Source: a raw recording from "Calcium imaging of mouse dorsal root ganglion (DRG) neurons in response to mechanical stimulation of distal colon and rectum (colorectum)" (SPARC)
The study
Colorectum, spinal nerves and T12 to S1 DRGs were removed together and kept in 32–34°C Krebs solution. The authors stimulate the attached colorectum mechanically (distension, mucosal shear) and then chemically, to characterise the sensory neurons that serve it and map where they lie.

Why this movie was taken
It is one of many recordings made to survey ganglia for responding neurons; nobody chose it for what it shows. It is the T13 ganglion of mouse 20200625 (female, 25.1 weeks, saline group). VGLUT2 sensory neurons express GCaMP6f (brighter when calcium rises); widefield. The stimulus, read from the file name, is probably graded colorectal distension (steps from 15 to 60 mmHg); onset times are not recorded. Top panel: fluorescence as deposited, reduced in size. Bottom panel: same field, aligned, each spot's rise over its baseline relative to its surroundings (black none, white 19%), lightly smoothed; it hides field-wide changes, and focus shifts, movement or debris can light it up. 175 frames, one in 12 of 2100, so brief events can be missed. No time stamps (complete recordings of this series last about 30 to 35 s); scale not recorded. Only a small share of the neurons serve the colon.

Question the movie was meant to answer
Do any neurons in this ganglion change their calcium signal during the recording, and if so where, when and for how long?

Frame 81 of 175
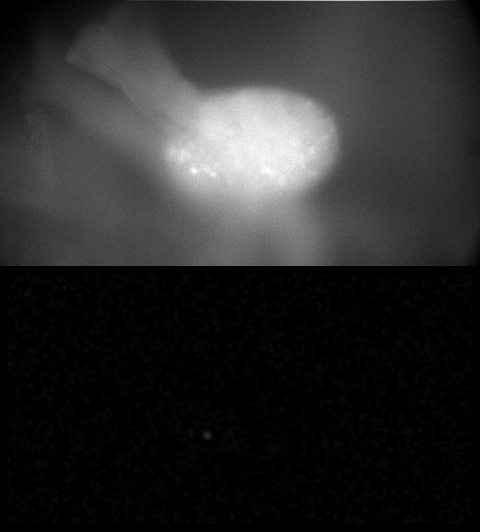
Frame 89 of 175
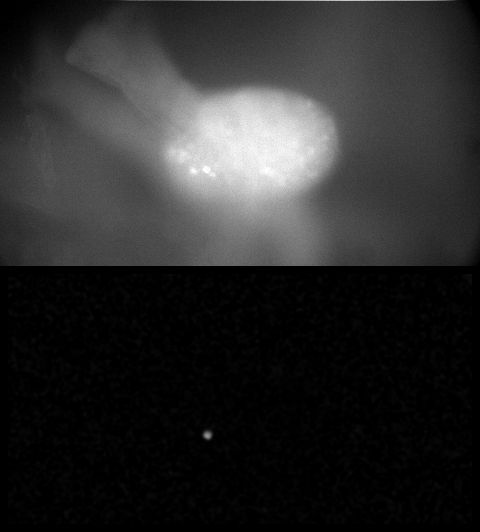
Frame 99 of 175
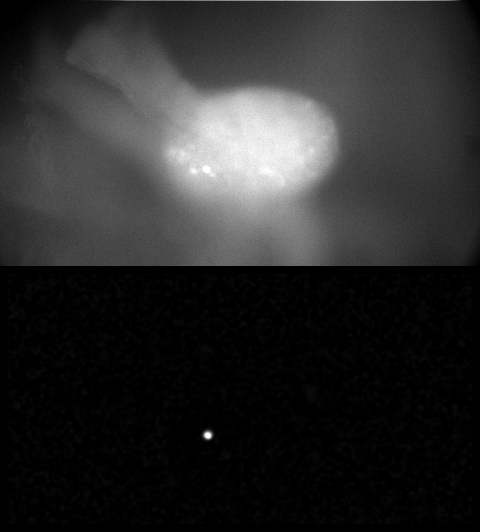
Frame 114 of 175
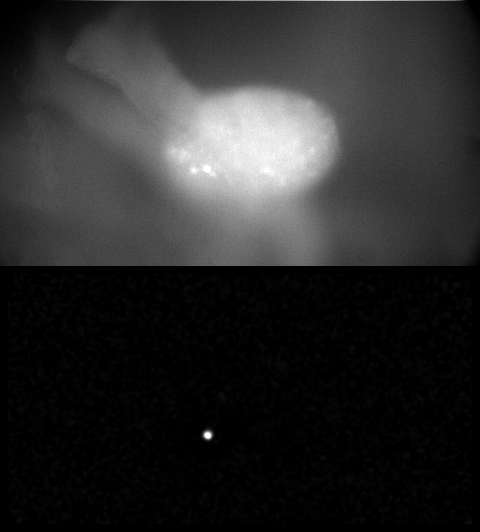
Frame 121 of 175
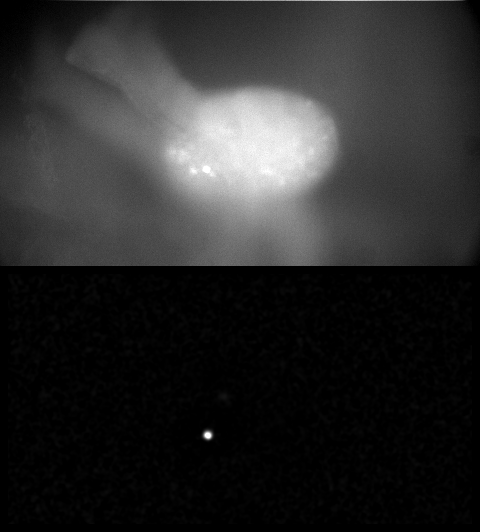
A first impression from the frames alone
One neuron makes a slow, smooth, very long calcium rise with no steps and no recovery. Seen: a compact, soma-sized GCaMP6f signal leaves the noise near frame 77, climbs at every sampled frame, reaches the 19% map ceiling near frame 95, levels off around frames 110-114, and sags only slightly by frame 175. At the usual recording length that is about 6 s to peak and at least 18 s in total. Known: single-spike GCaMP6f signals in similar ganglia recover in 1-2 s, and related recordings used 5 s pressure steps. Inference: the response outlasts single steps of that length and shows no separable spikes. It could be sustained, slowly adapting firing, or a slow calcium event without matching spikes (store release, failing clearance, depolarised soma). The shape is clear; the cause is open.

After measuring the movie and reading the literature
One gut-ganglion neuron switches on and stays on
In a mouse sensory ganglion still attached to the colon, one nerve cell brightens late in what is probably the second pressure step, keeps brightening when that pressure is released, and is still about four-fifths as bright at the end, though its flat top is partly an overloaded brightness scale and the cause was not tested.

One neuron, in one movie, turns on and stays on; why it does so could not be tested, because there is no voltage record, pressure log or full-rate trace.

The change is real. The cell is dim at first, sits between two steadily bright cells at the ganglion's edge, and is obvious in unaligned images. It leaves baseline at frame 77 and stays up to frame 175; no other part of the ganglion gains even a tenth as much. Tissue movement is below one pixel.

Its shape needs correcting. The soma reaches the top of the 8-bit scale from frame 85 and is mostly clipped from frame 91 on; the difference map clips too. The flat, stepless top is therefore partly processing or detector limit. The dimmer rim never saturates. It rises to a maximum near frame 111 and ends at about 81% of that (a check agrees). Persistence is genuine; flatness of the core is not evidence.

The missing stimulus timing can be inferred. The tissue shifts in four steps at about frames 26-49, 57-81, 89-114 and 121-146. At the record's 60 frames/s, which may not apply to this file, these last 5 s with 1.5-s gaps, like the published pressure steps. On this clock the cell starts about 4 s into the second step, keeps rising through the release, peaks late in the third and changes little at the fourth. It falls slightly in the third gap and after the fourth step, so weak pressure dependence remains possible. The reader's inference that the response outlasts single steps is supported for this cell; an ordinary step-following response is not.

The most likely cause is sustained firing blurred by summation and slow clearance. The same group reports that spikes above 4 Hz merge, but also that the signal returns in 1-2 s, so firing would have to last about 20 s. A slow calcium event or a failing cell is a serious rival, and spontaneous activity is not excluded.

Held signals appeared in two of five other movies, both from T13 of other mice: one of four distension movies and the single shear movie. The other layer of this ganglion shows no change at this place, which counts against a repeat unless that layer misses the cell.

The nearest paper, PMC7991386, does not discuss such signals in the text read, though its figures could not be seen. Plateau-like decays after long spike trains are known in other DRG neurons. I judge this a new case of a known kind, with a warning that bright responders in these prepared movies can be clipped.

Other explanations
1. Slow calcium event not matched by spikes (store release, failing clearance, depolarised or damaged soma): about 30%. For: late onset, rise continuing through release, little modulation by step 4. Against: slow decline rather than runaway; small fall in gap 3. Not separable here.
2. Spontaneous spike train unrelated to pressure: about 11%. For: in the shear movie a cell is already high at frame 1; onset does not coincide with a step edge. Against: the rise falls within the stimulus period, though that period is most of the recording, so this is weak.
3. Ordinary step-following distension response hidden by clipping: about 3%. Tested on unsaturated rim pixels: no return in gaps or after step 4.
4. Motion, focus or debris: under 1%. Subpixel motion, near-flat neighbours, fixed soma-shaped profile, present in unaligned pixels.
Processing: the 19% map ceiling and the 8-bit limit did produce the flat top. Local-baseline mapping and smoothing did not produce the rise (it is in raw pixels). Taking one frame in 12 can hide spikes or dips between samples but cannot create an elevation present across 98 successive intervals. Size reduction could soften the clipped edge, so amplitude is rough.

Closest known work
Nearest: PMC7991386 (opened): same group, preparation and stimulus; high-rate distension responses that do not resolve single spikes; single-spike transients about 1.3 s. Left as new: one somatic signal that begins late in a step and lasts about 20 s across later gaps; not described in the text read.
PMC6513768 (opened, passages): L5-S1; GCaMP6f returns in 1-2 s, summates above 0.5 Hz, unresolved beyond 4 Hz. Same indicator; no held signal in the passages read.
PMC6709205 (opened, passages): PV+ DRG neurons, GCaMP6s; after more than 50 action potentials transients can show a plateau in the decay or a slope change in the rise. Shape of this kind can follow spiking; different cells, indicator and stimulus.
PMC5106201 (opened, passages): in vivo GCaMP3; repetitive stimulation gives a gradual rise attributed to slow off-kinetics.
PMC13588332, PMC5117853 (opened, keyword passages only): nothing comparable found. PMC13254814, PMC4983623: abstract openings only.

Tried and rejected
Reading the plateau from core pixels or map: rejected, both clip. First map indexing used a wrong panel offset and gave meaningless values; corrected in a check. First registration script returned nothing; replaced by a gradient method. A rim estimate with a changing pixel set suggested a larger late fall; replaced by a fixed mask. Core-versus-halo regression for peak size was too noisy (6.5 to 14.4). The second neuron as a step-follower: not established, since its dip in gap 3 (2.83 to 2.35, SEM 0.18 and 0.32) is within noise and it declines during step 4. In 20200624 the rim trace has an unstable baseline and rises slightly before the core, so its unclipped course is uncertain. The pre-rise at frames 65-76: not established. A guessed PMC id opened an unrelated paper, not used. Step times in other movies are less clean.

